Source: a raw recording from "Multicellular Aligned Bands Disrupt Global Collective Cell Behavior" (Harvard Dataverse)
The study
The authors confine primary pig aortic valve interstitial cells (cell type inferred from the paper; files are unlabelled) to microcontact-printed circular collagen islands, nominally 400 µm across, on polyacrylamide gels of about 20 kPa, and study their collective behaviour. Separate experiments used time-lapse imaging or calcium depletion.

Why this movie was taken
It is one of a series of untreated islands imaged about daily, a collection that follows islands over days in standard medium (DMEM, 10% FBS). Grey is 10x phase contrast, about 1 µm per pixel (inferred); no fluorescence is shown. The four frames are culture days 1 to 4, at 0, 27.5, 50.8 and 80.1 h; day 1 is about 24 h after seeding. Per the paper, medium was changed every 48 h and a caspase dye (not shown) was added before imaging. Single cells cannot be followed between frames. The island was relocated and cropped each day, so position, focus and contrast vary; black margins lie outside the camera field. Background was evened out and one fixed contrast applied.

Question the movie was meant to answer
How do the number, shape and arrangement of cells on a confined island compare from day to day?

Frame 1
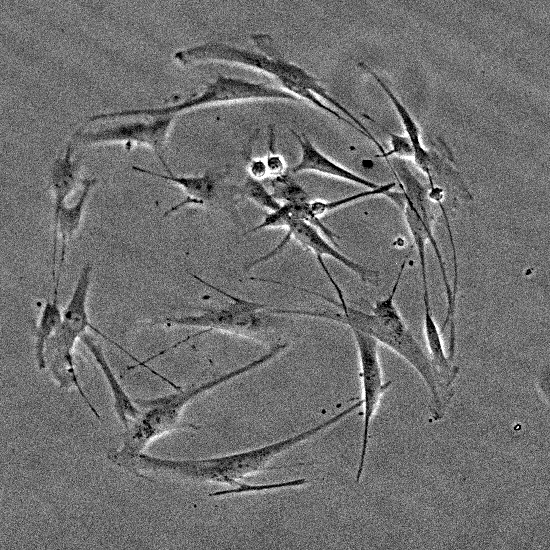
Valve interstitial cells are the fibroblast-like cells that maintain the collagen-rich matrix of the aortic valve leaflet. They grip collagen through integrin adhesions and pull on it with actomyosin, and in other work stiff substrates and serum push them toward a contractile, myofibroblast-like state. Here they can hold on only where collagen is printed on the roughly 20 kPa gel, so the island's edge limits spreading and migration. The series asks how proliferation, loss and crowding reshape this small population over four days.

About a day after seeding, the cells have attached and spread but are far from confluent. I estimate 20 to 25 of them, with wide stretches of bare substrate between. Most are spindle-shaped or stellate, with long thin processes, some reaching or crossing neighbours. Cells at the rim already lie lengthwise along it, bowed into arcs that trace the circle, probably because their adhesions stop where the collagen does. Interior cells point in many directions, and several overlap in a clump above the centre. Two adjacent round, phase-bright cells at that clump could be daughters of a recent division or loosely attached, dying cells; one frame cannot decide. Contractility itself is not visible here.

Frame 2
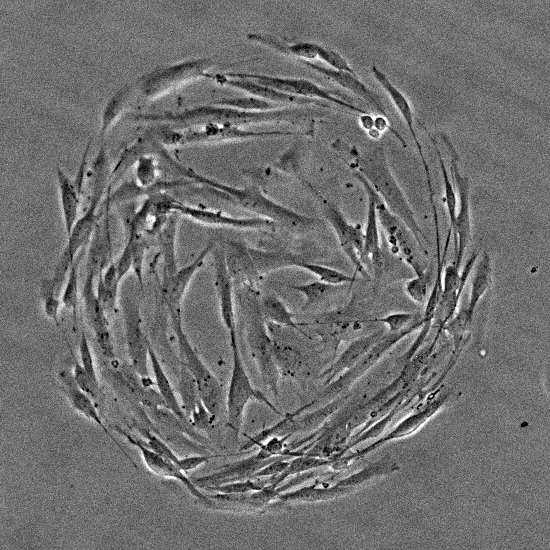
The population has grown sharply, and the added cells have turned the sparse rim into a circumferential band several cells deep. I estimate 60 to 80 cells, roughly triple the first count, though overlap makes this uncertain. Proliferation in serum is the likeliest main source, needing about one and a half doublings in 27 h; late attachment of floating cells could contribute.

Crowded rim cells are now slender spindles lying side by side along the boundary, most densely along the lower and side arcs. Alignment therefore reaches cells well inside the edge, probably because neighbours steer one another by contact. The interior remains looser, with broader cells, mixed orientations and some gaps. The earlier clump above the centre is gone, but a new one lies in the upper-left interior, where a rounded cell sits among spindles that spread rightward and downward from it.

A phase-bright cluster near the upper-right rim, two larger round bodies and a smaller one, could be dividing or dying cells, as could the rounded cell in the new clump. Dark granules are more numerous, possibly vesicles or cell debris; without the caspase signal, loss cannot be measured.

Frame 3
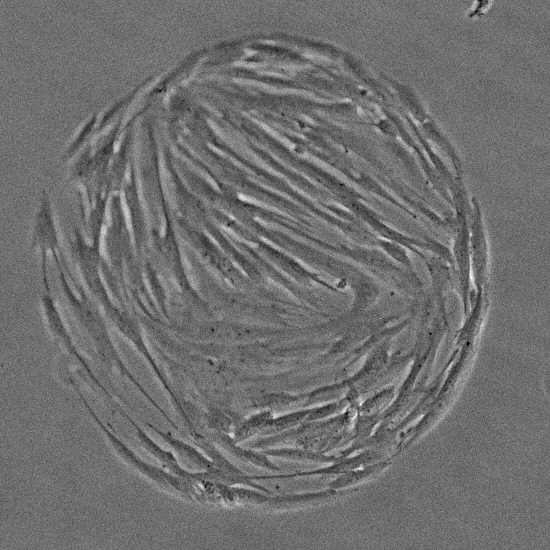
The cells have closed most of the interior gaps, and the island is now a nearly confluent sheet in which alignment extends from the rim across the interior. Continued proliferation is the likeliest cause, although overlap and indistinct borders prevent a reliable count.

Interior cells that pointed in many directions now lie as parallel spindles in a broad diagonal domain. They fan out from a focus near the upper-left rim and bend sharply toward the right side, where the domain meets cells following the lower arc. Crowded elongated cells probably align by contact, as in other spindle-cell monolayers. Because a tangential rim cannot be matched by one uniform interior direction, the orientation must break somewhere. Here it breaks mainly at two points about 300 µm apart, the fan and the bend, each a half-turn (+1/2) nematic defect. Other spindle-shaped cells cultured in small discs also settle into two such defects [PMC8767198].

Rim cells form a smoother band, looser at the lower left and interrupted on the left flank below the fan, where the outline steps inward by about 20 µm. The earlier bright cluster is gone, its fate unknown. Fewer granules could reflect medium change, clearance or softer focus.

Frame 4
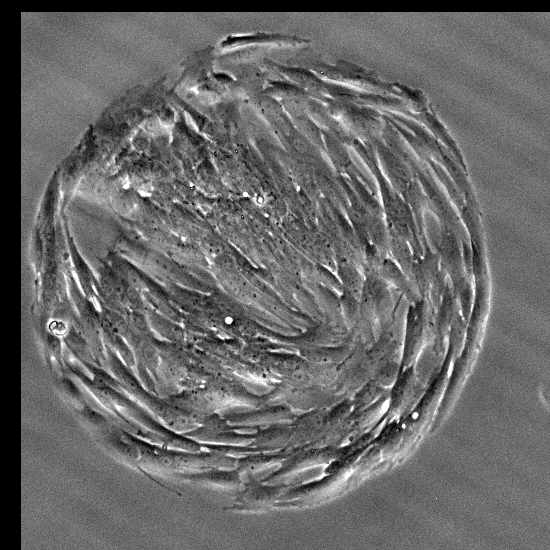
The island has become a more crowded, layered-looking sheet that largely keeps its cell alignment but has come apart along its upper-left and left margin. The diagonal domain and its bend persist, so this order probably outlasts individual cell movements. It is not static: cells across the domain now lie roughly 10 to 15 degrees steeper, and the bend sits about 65 µm further inward, inside a thick circumferential band. Continued proliferation probably adds cells, but overlap prevents a count.

The clearest change is the loss of the fan. Irregular, granular cells with blurred borders, in poor alignment, replace its left half, and at its former focus a notch now interrupts the once smooth rim band. About 150 µm from that focus, just inside the earlier break in the left rim, spindles have given way to a smooth patch about 40 µm across that resembles bare substrate. Its concave, taut-looking edges suggest that contractile cells pulled apart, although cell death or simple migration could also have cleared it. A very thin cell might still cover it.

Round bright bodies and a vacuolated body at the left rim may be dying cells or debris. Granules are more conspicuous, partly perhaps through sharper focus, so greater death is unproven.

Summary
Valve interstitial cells grip printed collagen and cannot settle beyond it, so proliferation turns into crowding, and crowding into alignment. At 0 h, roughly 20 to 25 spread cells left much of the island bare; rim cells already lay along the boundary while interior cells pointed many ways. By 27.5 h, about 60 to 80 cells filled it unevenly, forming a circumferential band of slender spindles around a looser interior. Division is the likeliest source, though none was seen to completion.

By 50.8 h (frame labelled 53 h), the sheet was nearly confluent. Interior cells lay parallel in a diagonal domain between an upper-left fan and a right-sided bend, two half-turn defects about 300 µm apart, probably because neighbours align by contact while the edge imposes tangential order. By 80.1 h, the sheet looked more crowded and perhaps layered. The domain persisted, slightly rotated and with its bend further inward, but the fan had been replaced by irregular, granular cells, the rim was notched at its focus, and a separate gap about 40 µm across had opened on the left flank. Contractility could have caused this; force and death were not measured.

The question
The movie answers partly. Shape and arrangement are clear: scattered spindle and stellate cells (0 h) become a rim band around a mixed interior (27.5 h), then a nearly confluent sheet with an aligned interior (50.8 h), which largely keeps its order but is locally disrupted by 80.1 h. Number is answered only early: it roughly triples from 0 to 27.5 h, then overlap and indistinct borders prevent counts. Density clearly rises to 50.8 h; further growth by 80.1 h is only probable, since sharper focus also makes cells more distinct. Daily frames of one island cannot separate division, late attachment, migration and loss.

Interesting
1. The notch and disordered cells at 80.1 h lie at the fan focus of 50.8 h; the gap lies about 150 µm away, beside an earlier break in the rim. In two of three sister untreated islands (12-2 and 24-1), the edge also opened a day later close to a fan focus. Orientation defects near an edge may concentrate stress or favour cell loss. Moderate confidence in the co-location, low in the cause: few islands, and local adhesion failure could explain it. Map orientation, traction and caspase signal hourly across many islands, with and without myosin inhibition.

2. At 27.5 h, spindles already spread rightward and downward from a clump in the upper-left interior, roughly 60 to 100 µm from the later fan focus, and a bend on the right lies within about 20 µm of its 50.8 h position. Early arrangement may seed the later pattern. Low confidence, because cells cannot be followed and several other defects of 27.5 h disappear. Track sparsely labelled nuclei and test whether early orientation predicts later defect positions better than chance.

3. My counts imply a doubling time of about 14 to 22 h if division alone explains the early rise. That seems fast for primary cells, so late attachment may contribute, or my counts may be off. Moderate confidence in the rise, low in the rate. Count labelled nuclei, add EdU, and wash off floating cells before day 1.

